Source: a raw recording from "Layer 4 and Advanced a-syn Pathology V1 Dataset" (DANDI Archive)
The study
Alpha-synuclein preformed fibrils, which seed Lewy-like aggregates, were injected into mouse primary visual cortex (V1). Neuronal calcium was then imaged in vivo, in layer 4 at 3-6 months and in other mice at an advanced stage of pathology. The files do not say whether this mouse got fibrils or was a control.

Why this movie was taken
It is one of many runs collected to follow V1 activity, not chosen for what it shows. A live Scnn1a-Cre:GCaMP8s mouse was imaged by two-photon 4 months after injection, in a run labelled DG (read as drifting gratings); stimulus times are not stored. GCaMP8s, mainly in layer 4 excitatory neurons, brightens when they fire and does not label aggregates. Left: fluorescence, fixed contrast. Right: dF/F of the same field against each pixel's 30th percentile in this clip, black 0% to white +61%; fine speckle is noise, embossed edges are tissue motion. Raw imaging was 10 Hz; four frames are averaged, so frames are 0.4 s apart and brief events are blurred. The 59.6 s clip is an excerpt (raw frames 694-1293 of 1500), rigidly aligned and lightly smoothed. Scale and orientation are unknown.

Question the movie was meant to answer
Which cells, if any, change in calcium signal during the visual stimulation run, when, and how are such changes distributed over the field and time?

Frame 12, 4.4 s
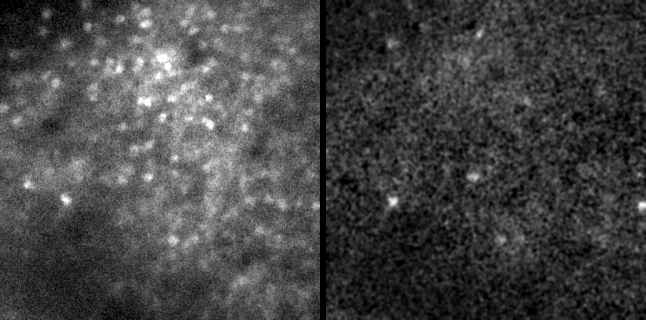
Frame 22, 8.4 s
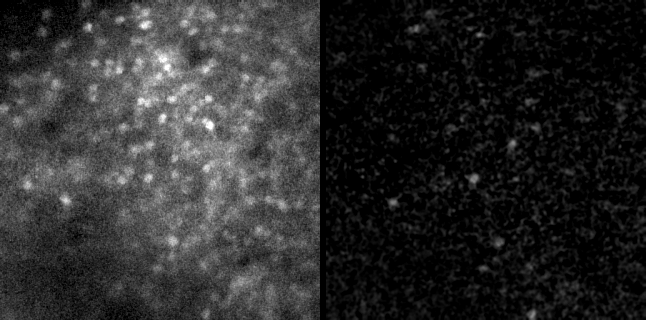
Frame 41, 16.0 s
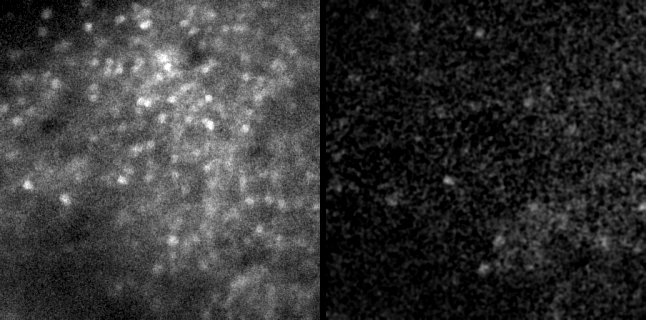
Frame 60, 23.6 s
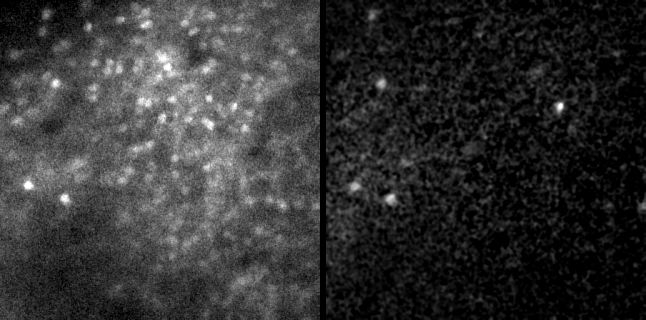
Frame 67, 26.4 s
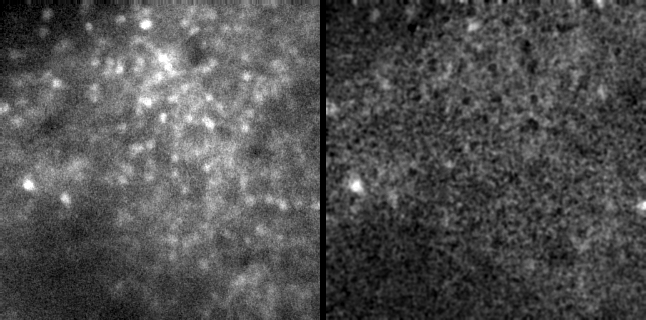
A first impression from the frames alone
Diffuse haze often rises one or two frames before the somata beneath it peak. Seen: haze is high at 4.4 s, then lower at 4.8 s when the central soma and the second upper cell are stronger. A haze patch confined to the lower right at 16.0 s precedes the strong lower-right cell at 16.8 s. Haze jumps at 50.4 s and the left-edge pair bursts at 50.8 s. Haze at 56.0 s precedes the central burst at 56.4 s. Inference: the haze may partly report dendritic or axonal drive that recruits somata, so local haze might predict where cells fire next. Limits: at 43.6 and 52.0 s haze and somata rise together, and falling haze can by itself make somata look sharper.

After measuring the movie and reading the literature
Background glow and nerve cells mostly brighten together
In this mouse brain movie the diffuse glow seems to come before individual cells peak, but in most cases (50 of 81 cell onsets) its biggest jump is in the same 0.4 s frame as the cell switching on, and it gave no usable forecast of which cells fire next, although a very small local lead remains unexplained.

The test that would settle this, lag at the original 10 Hz, cannot be run on these 0.4 s frames. No lead shorter than a frame can be excluded.

When cortex becomes active, cell bodies brighten and so does a diffuse haze made, by established knowledge, of dendrites, axons and out-of-focus cells. The first reader saw haze come first and suggested it might forecast which cells fire.

The impression is real for peaks. In the main clip local haze was maximal before the cell's peak in 54 of 169 cases, with it in 95 and after it in 20. But a peak is not a start. For 81 cell onsets, the largest haze step was in the same frame in 50, against a chance limit of 31; earlier lags (17 and 9) stayed within chance, though they outnumber later ones (5). At 4.4, 50.4 and 56.0 s, 3, 2 and 4 cells switch on in the very frame where haze jumps, with others joining a frame later; only the lower-right event at 16.0 s keeps a lead, resting on one cell. Same-frame onset repeats in all five other movies by this test, and in four of five when counted from haze rises.

Why does haze peak sooner? In mouse 1101 somata fade slowly and haze fast (per-frame persistence 0.80 against 0.27). A simulation with no lead reproduces the shape in its three clips. It fails in the other three mice, where fading is nearly equal yet haze still stands higher before peaks than after. Unequal fading is therefore inferred for one mouse, and another cause, perhaps early firing of unsampled cells, is needed elsewhere.

Does local haze forecast recruitment? It did not improve held-out prediction in any clip, and local was no better than distant haze. One result stands against me: in cells whose own signal was still flat, local haze change one frame earlier was 0.11 z above the field in 785 pooled events (p about 0.001, optimistic), although individually significant in one clip of six. Four-frame averaging could contribute: zero-lead simulation gives a small pre-onset rise, smaller than the 0.30 z seen in main. The neuropil subtraction rule can flip the sign of the lag. Motion and saturation do not account for the pattern.

The phenomenon is known: PMC6338468 reports neuropil leading somata and decaying faster, in striatum; PMC5519560 reports coherent V1 neuropil. No source paper was found. Fibril treatment is unknown, so nothing is claimed about pathology.

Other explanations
1. Local haze is drive that recruits somata: about 12%. The decisive 10 Hz lag test cannot be run. For: local haze change one frame before onset is above null in 5/6 clips (main 0.20 vs 0.153). Keeping only cells whose own raw signal was flat, it is individually significant in 1/6, but pooled it is 0.11 z against null 0.006 (-0.056 to 0.070), n=785, p about 0.001; that p is optimistic because annuli overlap and events cluster in frames. Against: adding near, far, local-residual or distant-cell haze to a cell's own past gave no held-out gain in any clip beyond +0.0001, and local was no better than distant (main -0.0047 vs -0.0058; a weak, one-frame test). Local haze level is higher one frame after onsets than before in 6/6 (main 0.656 vs 0.249). Cause is untested.

2. Early firing of unsampled cells, so the pooled signal starts before each sampled cell (proposed in PMC6338468): about 15%, may add to the main one and could explain the three mice where unequal fading fails. Untested.

3. Processing. Four-frame averaging can turn a start late in one frame into an apparent lead, and the more averaged haze crosses threshold sooner: zero-lead simulations gave +0.13 or +0.05 z at -1, less than the 0.30 seen. Neuropil subtraction changes the lag: deconvolved asymmetry in main is +0.171 with regression but -0.110 with r=0.7. Display: falling haze sharpens somata.

4. Motion or focus: unlikely (correlation 0.14 with shift step, -0.22 with sharpness).

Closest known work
Nearest: PMC6338468 (opened): striatal cholinergic neuropil rises about 2 s before somatic events, decays faster (2.32 vs 4.35 s), is near-identical over the field, and is read as pooled back-propagating spikes. Same: haze ahead of soma, widespread, faster decay (here in mouse 1101). Differs: microendoscope, GCaMP6s, striatum; here the lead is in the peak, hardly in the onset.
PMC5519560 (opened): mouse V1 L2/3 neuropil under gratings coherent to 200 um; over-correction delays the visual response peak. Differs: layer 2/3; no haze-leads-soma result in the passages read.
PMC10060165 (opened): jGCaMP8 gives strong neuropil signals, with rapid transients in axons and dendrites. Differs: no haze-soma lag in passages read.
PMC8643497 (opened): fibril-injected mice, S1 layer 2/3; neuropil only corrected for.
PMC6664352 (not opened): review of calcium in compartments.
Left as new: only the weak pooled local lead in layer 4, unexplained.

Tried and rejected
Raw lag correlation: with regression subtraction, haze-leads asymmetry exceeds its null in 3/6 clips (the three of 1101: 0.089, 0.056, 0.056) and not in the other three mice. Deconvolution: regression gives a haze lead outside null in 5/6 clips; r=0.7 gives the opposite outside null in 2/6 (16238856, 16238858), a lead in 1/6 (16239236); so the rule decides the sign. Held-out prediction: no gain. Decay-only explanation for all mice: rejected, fails in 3/6 clips. Saturation: 31 of 64 main ROIs touch the display ceiling at least once; in the 33 that do not, onset haze -1/0/+1 is 0.24/1.32/0.29 and peak 0.71/1.21/0.32, unchanged in shape. Motion: small. Positive control: lag-0 local coupling is easily found (0.858 vs null 0.219). 10 Hz lag test: cannot be run on these 0.4 s frames.

